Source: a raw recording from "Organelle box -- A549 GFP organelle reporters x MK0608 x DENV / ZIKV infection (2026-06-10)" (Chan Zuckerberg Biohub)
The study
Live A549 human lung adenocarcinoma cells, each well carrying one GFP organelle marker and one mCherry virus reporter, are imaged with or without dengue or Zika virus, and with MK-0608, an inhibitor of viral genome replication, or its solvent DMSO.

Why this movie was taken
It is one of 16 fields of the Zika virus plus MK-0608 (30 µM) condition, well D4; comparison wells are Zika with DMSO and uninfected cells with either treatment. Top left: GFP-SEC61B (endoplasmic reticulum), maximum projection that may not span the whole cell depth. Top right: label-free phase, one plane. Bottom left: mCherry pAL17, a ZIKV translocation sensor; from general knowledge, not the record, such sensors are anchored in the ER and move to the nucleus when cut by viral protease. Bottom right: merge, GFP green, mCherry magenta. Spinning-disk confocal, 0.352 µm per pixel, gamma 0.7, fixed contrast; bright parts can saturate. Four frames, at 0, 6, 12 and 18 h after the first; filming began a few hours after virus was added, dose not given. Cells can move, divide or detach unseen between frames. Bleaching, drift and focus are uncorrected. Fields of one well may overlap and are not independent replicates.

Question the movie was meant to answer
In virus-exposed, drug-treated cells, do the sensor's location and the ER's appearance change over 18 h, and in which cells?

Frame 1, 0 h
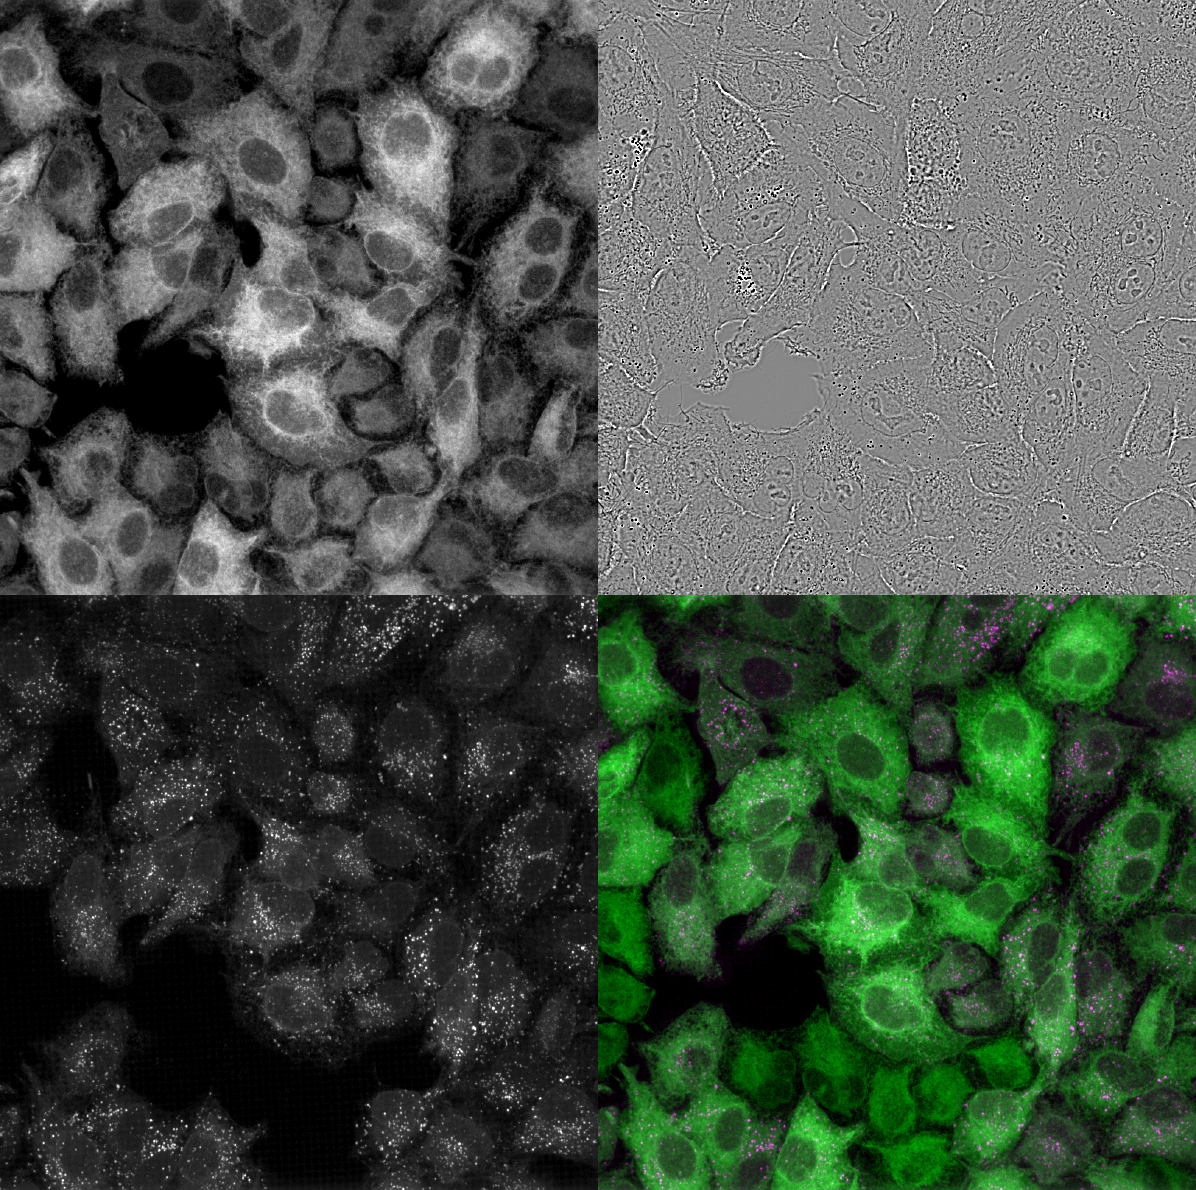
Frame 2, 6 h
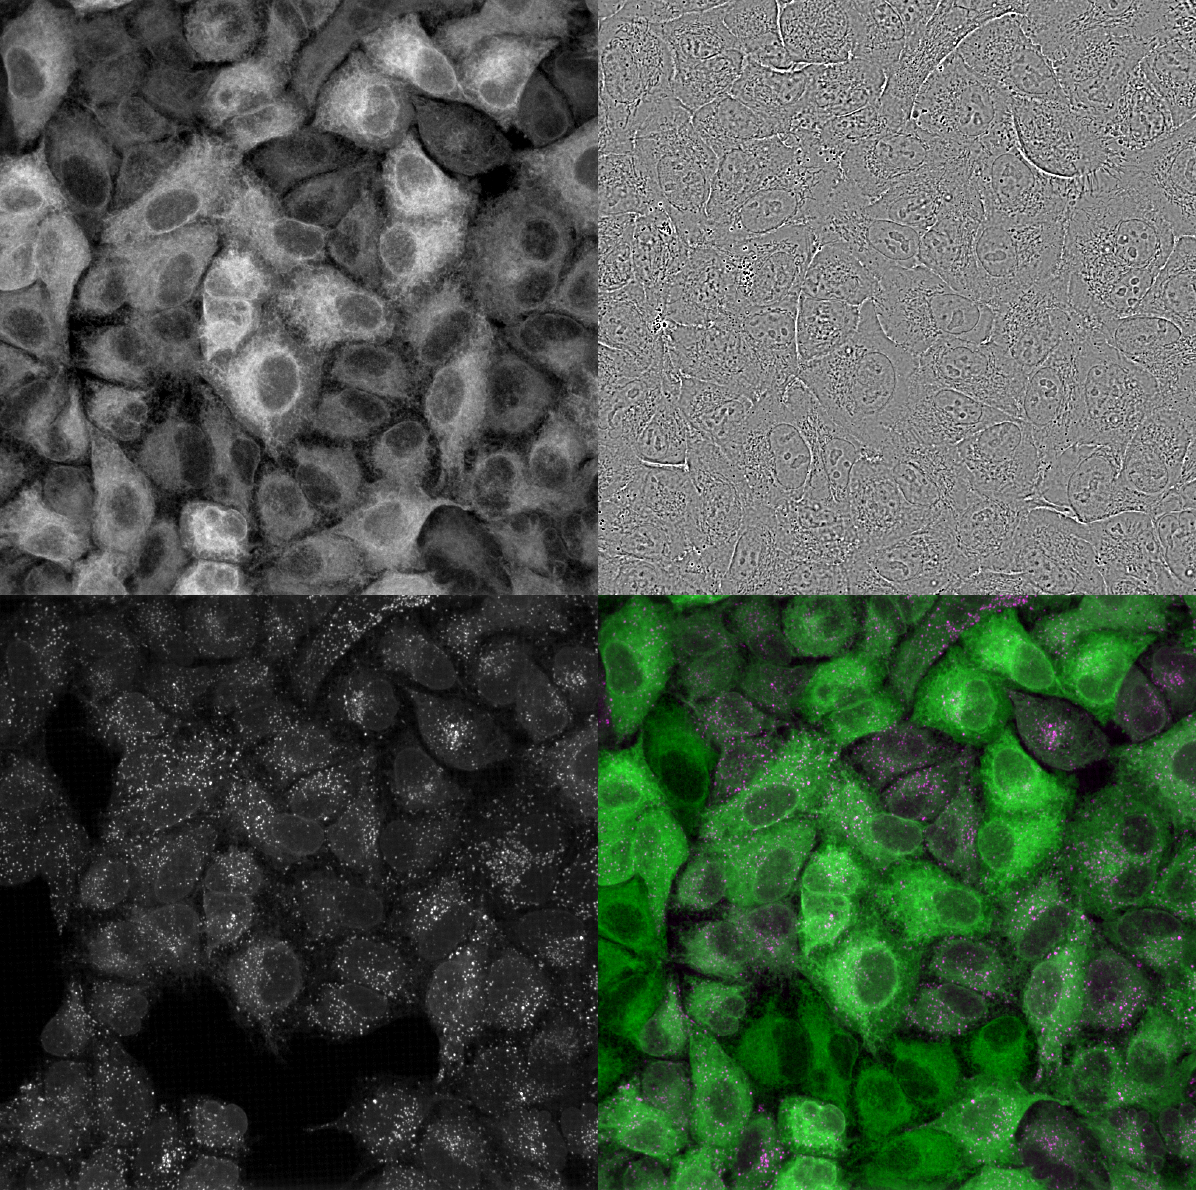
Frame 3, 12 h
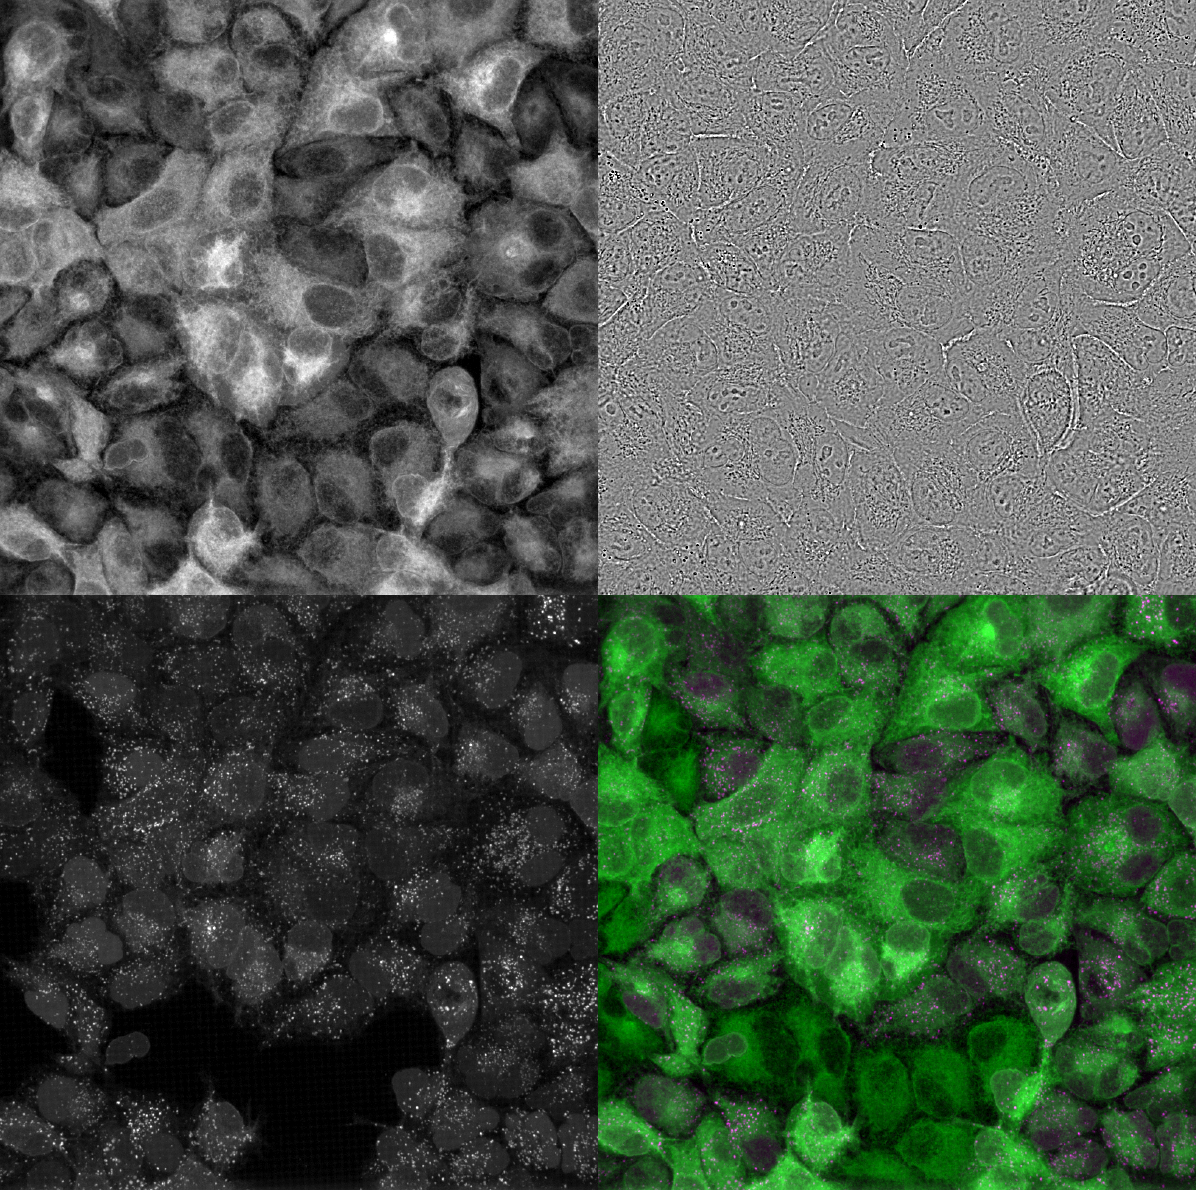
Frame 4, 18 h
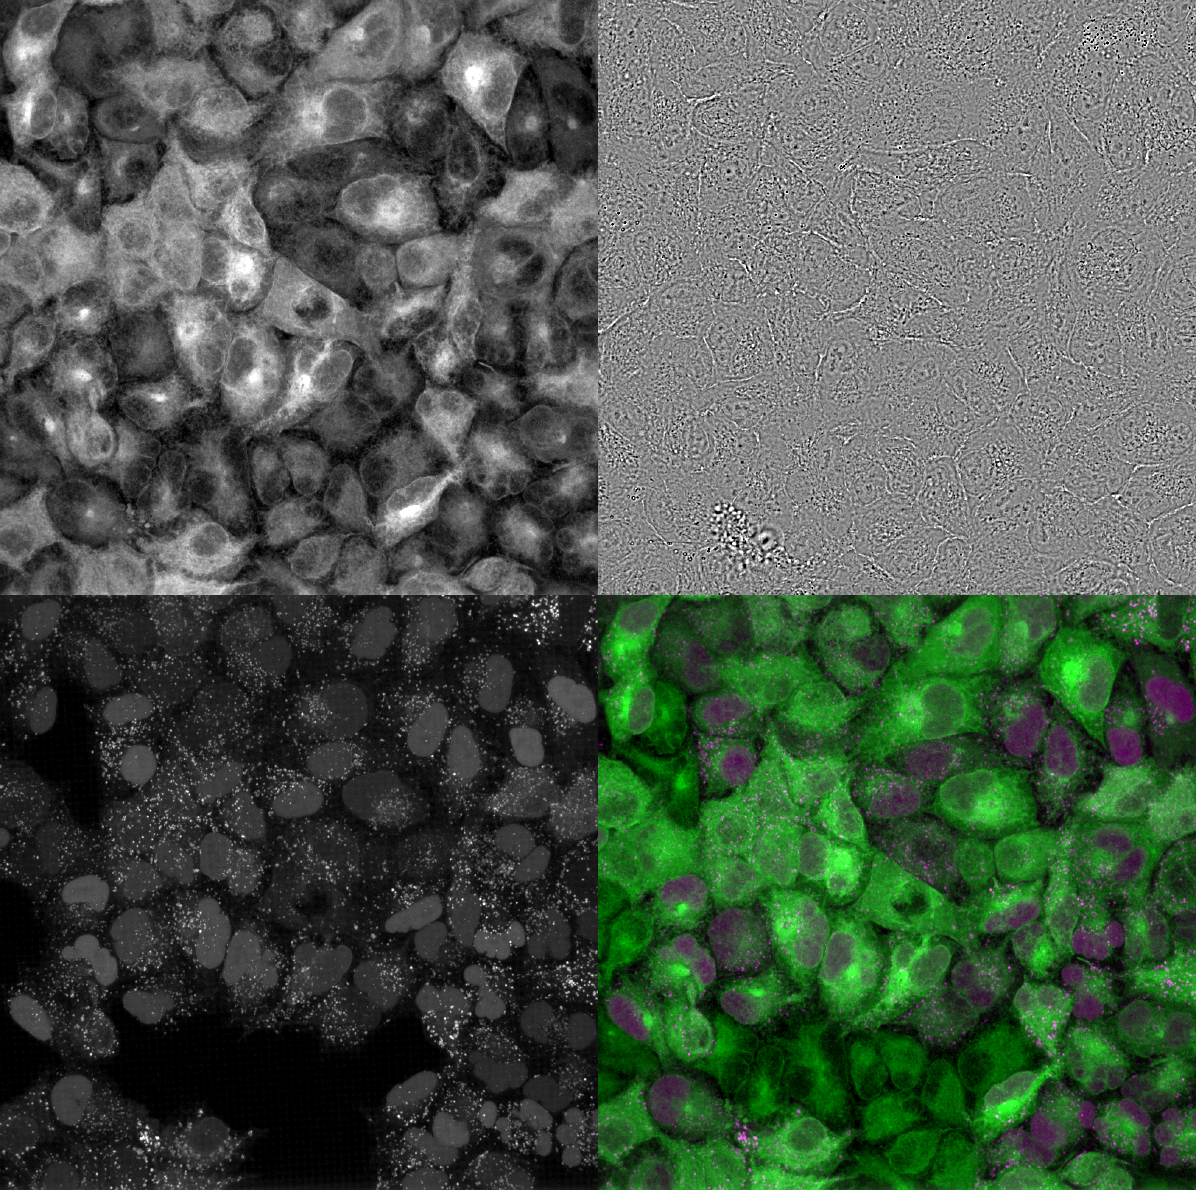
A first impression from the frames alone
Late, uneven sensor release despite MK-0608. Frames show: reporter nuclei are dim or cytoplasm-like at 0 and 6 h, rise modestly at 12 h and are clearly nuclear in many cells at 18 h, while the ER-like sensor pattern fades. Established: a chain-terminating nucleoside should block genome copying but not translation of incoming RNA. Inference: viral protease builds up slowly in treated cells. Either polymerase block is incomplete, or protease made from incoming genomes accumulates until it passes the sensor's threshold. Comparison wells recorded in the notes make leak or drug effect alone unlikely, but each condition is one well.

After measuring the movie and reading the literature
Antiviral delays, but does not stop, Zika sensor
In one well of Zika-exposed cells given a drug that blocks copying of the viral genome, a sensor designed to be cut by the viral protease had moved into 50 of 114 scored nuclei by 18 h of filming, later and more weakly than in the one untreated infected field checked; whether some genome copying continued was not tested.

The mechanism is untested: no viral RNA, dsRNA or protease was measured. What is seen is a late sensor shift in one drug-treated, virus-exposed well.

At 0 h the sensor is a faint ER-like haze plus puncta, and 1 of 31 nuclei exceeds a control-based nucleus/cytoplasm cutoff. At 18 h, among nuclei picked on the GFP image without looking at the sensor, 17 of 32 do so in this field, 23 of 46 in D4_5 and 10 of 36 in D4_6: 50 of 114 in all. Uninfected drug-treated cells give 2 of 28. My earlier 69% for this field came from sensor-picked nuclei and was too high. The named binucleate cell rises from 0.81 to 0.96, 1.39 and 1.99, though only one of its nuclei passes the cutoff. Nuclear signal is uneven, but just as variable at 0 h, so unequal infection is not shown.

Automated counts of bright smooth nuclei at 0/6/12/18 h are 3/0/6/31 here, against 0/11/21/32 in one Zika + DMSO field, with little change in one field of each uninfected condition. Treated nuclei at 18 h are also dimmer than untreated ones (median 121 against 222). So the shift is later and weaker with drug, by roughly 6-12 h at this frame spacing.

The first reader left two causes open: an incomplete block, or protease made from incoming genomes. The GFP panel leans towards the first but does not settle it. Bright juxtanuclear ER clumps resembling untreated infection mark 13 of 32 cells here and 11 of 46 in D4_5, against 1 of 28 uninfected; but D4_6 has 1 of 36 despite its sensor shift. Within the main field, brighter nuclei go with stronger ER peaks (rho 0.47), but uninfected cells show a similar trend (0.38; 0.49 for N/C) and Zika + DMSO does not (0.12), so I discard that link. Maximum projection and cell rounding could produce it; they do not readily explain flat, filled nuclei that appear only with virus.

Published potency allows leakage: the same compound cut ZIKV RNA by 1.7 log10 at 22 µM in Vero cells, yet 11 µM nearly abolished antigen. ER-anchored sensors shift from 8-12 h in dengue infection, and one-sided clustering of ZIKV replication vesicles is known in A549. Dengue membrane packets can form without RNA replication, which keeps the rival alive.

I commit to delayed, incomplete inhibition at 0.55, incoming-genome translation at 0.22. PMC4862633 is the nearest paper; only the live per-cell view in A549 is left as new. The result is real in these fields but largely expected.

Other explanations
1. Protease from incoming genomes alone, no replication (about 0.22). For: translation does not need the polymerase; D4_6 shifts with little ER change; dengue membrane packets can form from polyprotein without replication. Against: the rise is late, where a fixed template pool might be expected to give an early, flattening rise (inference; slow cleavage or stable protease could delay it), and ER clumping is clear in 2 of 3 fields.
2. Late or second-round infection, drug depletion, or drug added after replication began (about 0.15). Not testable: the record gives neither dose of virus nor time of drug addition.
3. Drug effect, spontaneous leak, or stress (about 0.04). Against: 2 of 28 nuclei in uninfected + MK-0608; one field only. Virus-plus-drug stress cannot be separated.
4. Projection, focus, crowding, display (about 0.03). GFP is a maximum projection, and the sensor's projection is not stated; rounding or thickening could change N/C and raise ER peaks, and probably explains the uninfected correlation. It does not readily explain filled, flat nuclei well above cytoplasm absent from the two uninfected fields. Fixed contrast, stable median.
5. Resistant variant within 18 h (about 0.01): many cells shift together.

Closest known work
Nearest: PMC4862633 (passages read): same compound (7DMA) against ZIKV in Vero cells; partial dose-dependent inhibition, RNA synthesis from 10-12 h, delayed disease in mice. Differs: bulk or endpoint assays, no live protease sensor, not A549. Left as new: only the live, per-cell view of a late sensor shift under the drug in A549, in one well.
PMC9640912 (passages read): ER-anchored cleaved reporter moving to the nucleus from about 8 h in dengue, with rising ER signal; ZIKV protease by transfection; no polymerase inhibitor seen in passages read.
PMC12336820 (passages read): same reporter family in dengue; onset about 8 or 12 h depending on cleavage sequence.
PMC13288479 (passages read): ZIKV/WNV replication vesicles cluster on one side of the nucleus in A549 (about 80% of ZIKV-infected cells by 24 h); nucleoside treatment not seen in passages read.
PMC6508626 (passages read): dengue membrane packets form without RNA replication.
PMC12928577 (passages read): MK-0608 active against dengue in A549, antigen at 24 h; dose curve not seen.
PMC7708840 (abstract only): ZIKV dense tubular ER matrices.

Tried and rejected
Sensor-picked nuclei at 18 h (69% of 49) replaced by GFP-picked (17 of 32) after finding selection bias.
Sensor-ER correlation within main (rho 0.47) dropped as evidence: uninfected cells give a similar value, and D4_6 and Zika + DMSO do not. It partly reflects how the ratio is built (ER peak ratio falls with GFP median, rho -0.60).
First automated detector outlined puncta-rich cytoplasm; first N/C ring included empty gaps and gave ratios up to 31.
Automated ER-clump counts have high 0 h values (13-23 in all fields at the 2x cutoff), so only later differences count.
Searches for a live sensor with a nucleoside inhibitor found no direct match.

